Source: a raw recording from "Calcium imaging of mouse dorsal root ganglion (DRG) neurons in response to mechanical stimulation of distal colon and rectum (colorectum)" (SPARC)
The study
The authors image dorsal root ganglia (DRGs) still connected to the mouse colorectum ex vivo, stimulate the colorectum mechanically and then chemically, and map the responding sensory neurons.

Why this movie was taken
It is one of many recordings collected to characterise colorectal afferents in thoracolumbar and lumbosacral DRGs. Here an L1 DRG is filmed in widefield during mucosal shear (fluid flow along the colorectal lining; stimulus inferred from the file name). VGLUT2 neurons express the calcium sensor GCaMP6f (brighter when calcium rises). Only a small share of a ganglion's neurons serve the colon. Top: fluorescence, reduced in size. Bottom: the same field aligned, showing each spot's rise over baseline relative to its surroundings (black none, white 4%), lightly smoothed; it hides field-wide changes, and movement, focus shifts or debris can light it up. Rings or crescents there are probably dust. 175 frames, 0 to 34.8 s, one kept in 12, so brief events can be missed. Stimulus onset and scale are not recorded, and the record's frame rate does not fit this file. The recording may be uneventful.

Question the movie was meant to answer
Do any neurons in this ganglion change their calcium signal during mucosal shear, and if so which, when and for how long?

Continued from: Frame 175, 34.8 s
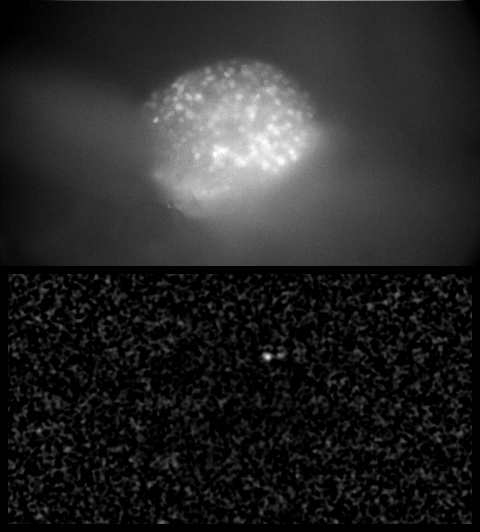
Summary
L1 sensory neurons can carry mechanical signals from the colorectum to the spinal cord. If spikes invade the soma, calcium enters through voltage-gated channels and GCaMP6f brightens, so a few spikes appear as small brief rises and trains as plateaus.

Here three neurons toward the tapering edge of the ganglion were probably firing, while most VGLUT2 somata showed no clear change. The edge neuron was slightly raised at 0.0 s, rose from 0.6 to 0.8 s, stayed near the 4% ceiling from 2.8 to 4.0 s, then burst irregularly until about 14 s, with small rises near 15.8 and 16.8 s. The inner neuron rose from 6.4 s, was near the ceiling from 8.0 to 9.2 s, reached noise by 12.0 s and gave weak rises until about 17.4 s. Both were quiet from 17.8 to 19.8 s, apart from a possible edge flicker near 19.4 s. A third cell between them fired briefly at 3.8 s, then in small repeated bursts from 20.6 s. The inner neuron returned at 25.6 s, sat at the ceiling from 31.8 to 34.4 s, its strongest discharge, and was falling but still raised at the end. The edge neuron gave only weak late bursts.

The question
The movie answers this partly. Three neurons changed their calcium, in bursts of roughly 0.5 to 2 s and discharges of several seconds. The clearest frames are 3.4 s (edge neuron), 8.0 to 9.2 s (inner neuron), 23.0 s (the cell between them) and 31.0 s (inner cell and neighbour together); 18.8 s shows all three silent. Fixed, compact spots with separate time courses, in tissue that barely moved, argue against movement. A lower-ganglion site with rises of about 1% at 15.4, 18.8 and 22.8 s, and a tiny one nearer the nerve-like band, are only candidates.

The movie cannot show that shear caused the firing, because its onset is unknown. Mucosal afferents are described as generally silent at rest and firing briefly when the mucosa is touched, and combined muscular-mucosal afferents as confined to the pelvic pathway (PMC6288476). That favours a stimulus if these cells are mucosal, but their class is untested. Another shear film of what looks like the same ganglion, at a different focus, also has cells active from its first frame, so stimulation may precede the recording; spontaneous firing would look the same. Durations are uncertain: a similar preparation was filmed at 100 frames per second (PMC6513768), at which these 2100 frames would last 21 s, not 34.8 s.

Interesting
1. The active neurons lie close together. They could share a peripheral target or nerve branch, or interact locally; with three cells, chance is also possible. Confidence is low. Retrograde tracing from the colorectum and repeated mapping across ganglia would test for clustering.

2. The strongest activity passes from the edge neuron early to the inner neuron late, whose final discharge is about twice its first. The endings may adapt differently, the stimulus may shift along the mucosa, or each cell may burst spontaneously. The change itself is fairly certain, its cause is not. Repeated, time-stamped shear with no-flow controls, then cutting the colonic nerve supply, would separate these.

3. The inner neuron and its neighbour often burst separately but rise almost together at 31.0 s, after which only one sustains its signal. Between 20 and 31 s their fast fluctuations are no more related than chance predicts, so neither turn-taking nor steady coupling is supported. A shared pulse of input at 31.0 s, or chance, could explain the joint rise. Confidence is low. Longer recordings with the omitted frames restored, and gap-junction blockers, would help.

